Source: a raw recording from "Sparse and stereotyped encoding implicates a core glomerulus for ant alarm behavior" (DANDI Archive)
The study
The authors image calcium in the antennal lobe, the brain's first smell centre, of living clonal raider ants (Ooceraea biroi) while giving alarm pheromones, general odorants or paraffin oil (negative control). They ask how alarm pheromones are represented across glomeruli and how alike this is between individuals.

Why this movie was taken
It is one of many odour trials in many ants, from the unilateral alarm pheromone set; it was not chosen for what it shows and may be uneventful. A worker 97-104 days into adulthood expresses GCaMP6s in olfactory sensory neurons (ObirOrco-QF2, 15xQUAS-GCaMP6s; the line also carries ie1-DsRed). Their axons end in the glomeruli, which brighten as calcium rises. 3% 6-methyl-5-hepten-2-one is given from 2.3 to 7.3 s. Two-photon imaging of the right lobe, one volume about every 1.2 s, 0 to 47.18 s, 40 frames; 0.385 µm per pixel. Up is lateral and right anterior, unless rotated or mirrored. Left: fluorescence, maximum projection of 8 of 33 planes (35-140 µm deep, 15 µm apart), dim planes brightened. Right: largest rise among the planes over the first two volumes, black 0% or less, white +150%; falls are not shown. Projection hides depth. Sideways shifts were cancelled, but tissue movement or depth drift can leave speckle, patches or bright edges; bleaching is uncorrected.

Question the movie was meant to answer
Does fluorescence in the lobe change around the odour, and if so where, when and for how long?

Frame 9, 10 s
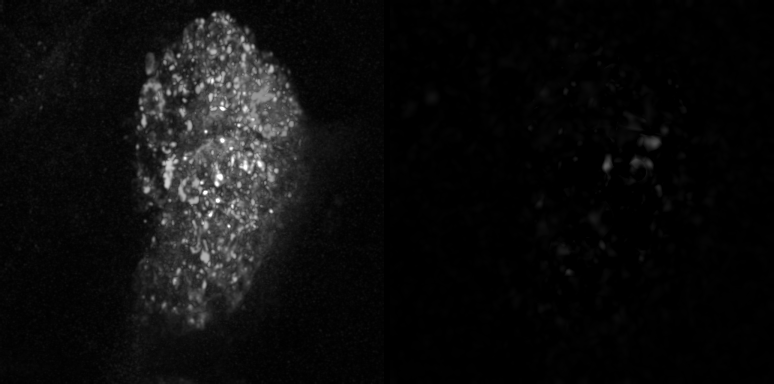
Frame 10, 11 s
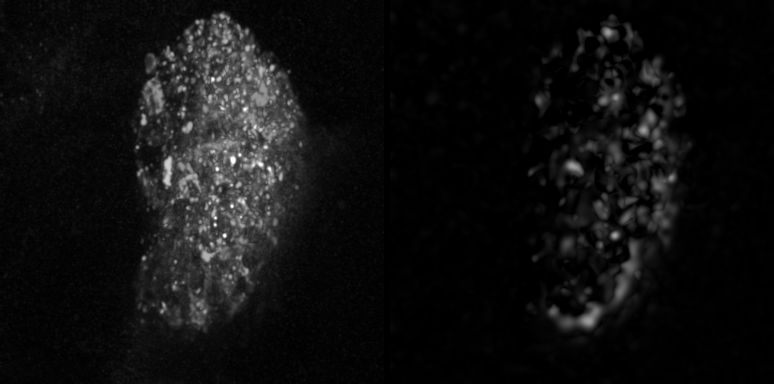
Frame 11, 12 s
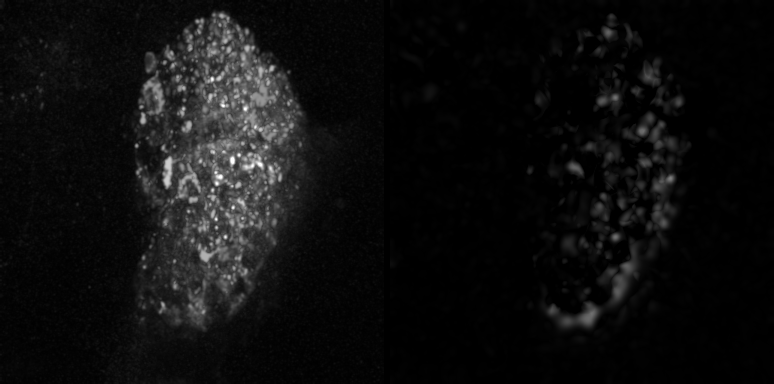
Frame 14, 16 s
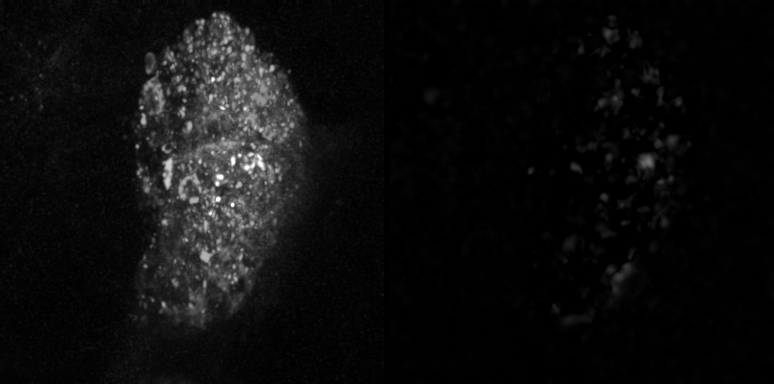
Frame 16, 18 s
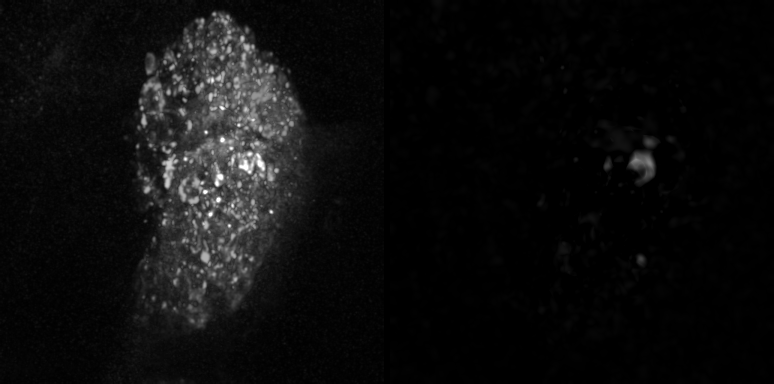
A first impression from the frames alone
One glomerulus carries a late calcium rise that far outlasts a 5 s odour pulse. Seen: a patch begins to brighten at about 7 to 10 s. It is about 43% above start by 18 s, holds about 40% to 33 s and is still about 25% up at 47 s, while the rest of the lobe dims. It survives the 38 s shift that nearly removes a border streak. Established: GCaMP6s fades within seconds once calcium falls, so the plateau implies calcium that stays high. Inference: a narrowly tuned receptor channel with prolonged firing, slow odorant clearance or slow terminal calcium removal, which could keep an alarm signal present after the plume has gone. Notes report a late, lasting rise at a corresponding place in a second trial of this ant and in two other ants.

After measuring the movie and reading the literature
Ant smell signal persists long after odour ends
After a 5-second puff of one alarm scent, the same small spot in the brain's smell centre brightened slowly and was still bright about 40 seconds later in three of three trials in two ants, and weakly in one trial in a third ant; the cause of this persistence was not tested.

Axons of olfactory neurons that share a receptor meet in one glomerulus, so a brightening confined to one glomerulus points to one input channel. Tests that could decide the cause were not available: there was no paraffin oil trial, matched dose, odour measurement at the antenna, three-dimensional registration or spike recording.

What is seen: in this trial a site about 12 um across begins to brighten at about 7-10 s, is lost in a tissue shift at 11-15 s, reaches about 60% above the rest of the lobe by about 20 s and is still 44% above it at 47 s. The lobe dims meanwhile, so bleaching or gain is not the cause. By the very end the site is no longer the largest change in the lobe.

The rise is clear in 3 of 4 trials of this odour, from two ants, and weak in the one trial of a third. With the place predicted from lobe alignment alone, the strongest late rise fell 5 and 3 px from it in the repeat and in ant 2; ant 3 failed this test. Movement is the chief rival and clearly distorts the numbers: in the repeat the signal varies with displacement (r = -0.86), and the same site rose briefly by up to 26% with displacement in the 4-methyl-3-hexanol trial. But in the late frames that best match baseline the rise remains in all four trials and is absent in the 4-methyl-3-hexanol trial. Maximum projection of 8 planes may alter size, onset and ring shape, and leaves depth unproven.

In the same ant, 4-methyl-3-hexanol lit another site, which halved by 25 s and kept about 10%. Rough decay constants are 12 s there and 76 s or more here. The indicator can therefore fall in this preparation, and the plateau implies lasting calcium. That is one comparison trial, at 48% rather than 3%, in a different glomerulus.

What is untested: lingering odour, slow receptor shut-off or slow calcium removal could each explain persistence; the slow climb after the valve closes favours the first two. Whether the ant uses an alarm signal 'kept present' is unknown.

The source paper could not be opened; its title claims stereotyped coding and it may well plot this trace. The nearest paper opened shows odorant-dependent firing lasting minutes in fly neurons; the group's follow-up notes a slow decline for 3-hexanone in another ant glomerulus. What remains as new is at most another case, in an ant, with slow onset. Decisive tests: odour measured at the antenna, matched doses, paraffin trials and sensillum recordings.

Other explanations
1) Movement or depth drift. For: the steep rise in the main movie follows a shift; in the ant 1 repeat the site varies with image displacement (r = -0.86 late, -0.92 early), and in ant 3 it does so the other way (r = +0.80), so sizes and onsets are distorted. In the 4-methyl-3-hexanol trial the same site rises to +26% in frames 3-9 in step with displacement (r = -0.76) and then falls to about 0: movement, or a brief weak response, can mimic the early part. Against: late frames with the best-matched image still show +55-60% (main), +76-91% (repeat), +66-91% (ant 2), +41-53% (ant 3), and about -2 to -7% for 4-methyl-3-hexanol. About 8% as sole cause in the clear trials.
2) Odour sticking in vial, tubing or antenna: slow onset and plateau fit; not excluded. The quick 4-methyl-3-hexanol response argues only weakly against, as compound, dose and glomerulus differ.
3) Air or mechanical after-effect: against, absent in 2 of 2 other-odour trials; no paraffin trial. About 3%.
4) Spontaneous activity: unlikely, follows odour in 3 of 3 clear trials.
5) Bleaching or gain: excluded, lobe dims while the site rises.

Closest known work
Nearest opened: PMC4735300 (passages): Drosophila Or42b neurons fire for minutes after a 0.5 s pulse of certain odorants, while others end in seconds. Same: odorant-dependent persistence in sensory neurons. Differs: fly, spikes, fast onset. Left as new: a possible case in an ant glomerulus, with slow onset, unless the source paper reports it.
PMC11265976 (opened): same ant, indicator and kind of rig; few stereotyped alarm glomeruli and one slow decline (3-hexanone in PGb, slower in old ants). Differs: odour.
PMC10334690 (source; not openable): same recordings.
PMC5960692 (passages): prolonged post-odour calcium in fly sensory axons; differs: fly, 10 s pulses.
PMC4177743 (passages): SNMP1 loss gives delayed onset and very slow termination; differs: mutant fly.
PMC3499765 (abstract opening only): dynamics depend on receptor type.
PMC9941220 (passages): alarm behaviour, no dynamics in the glomeruli.

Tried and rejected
Projection and display: the maximum projection of 8 of 33 planes hides depth and can pick another plane's bright pixels after a shift; the rise map hides falls and produces false 'late sites' whose fluorescence falls (same-ant repeat x=168, y=153; ant 3 x=171, y=173), so claims rest on the left panel. The two-volume baseline is noisy. These could distort size, ring shape and onset; they are unlikely to put a lasting rise at the same place in 3 of 3 clear trials and not in the other-odour trials, but identity of the glomerulus in depth is unproven.
Early claim that the onset precedes movement: holds in the main movie (correlation 0.98 in frames 7-9) but is not safe in the repeat or ant 2, where early rises follow displacement. Ant 3: z about 1.6-4 and not the top site. Isopropanol disk: broad drift to +19%, or +17% at the blindly aligned place. Source full text: two failed attempts; no preprint found.

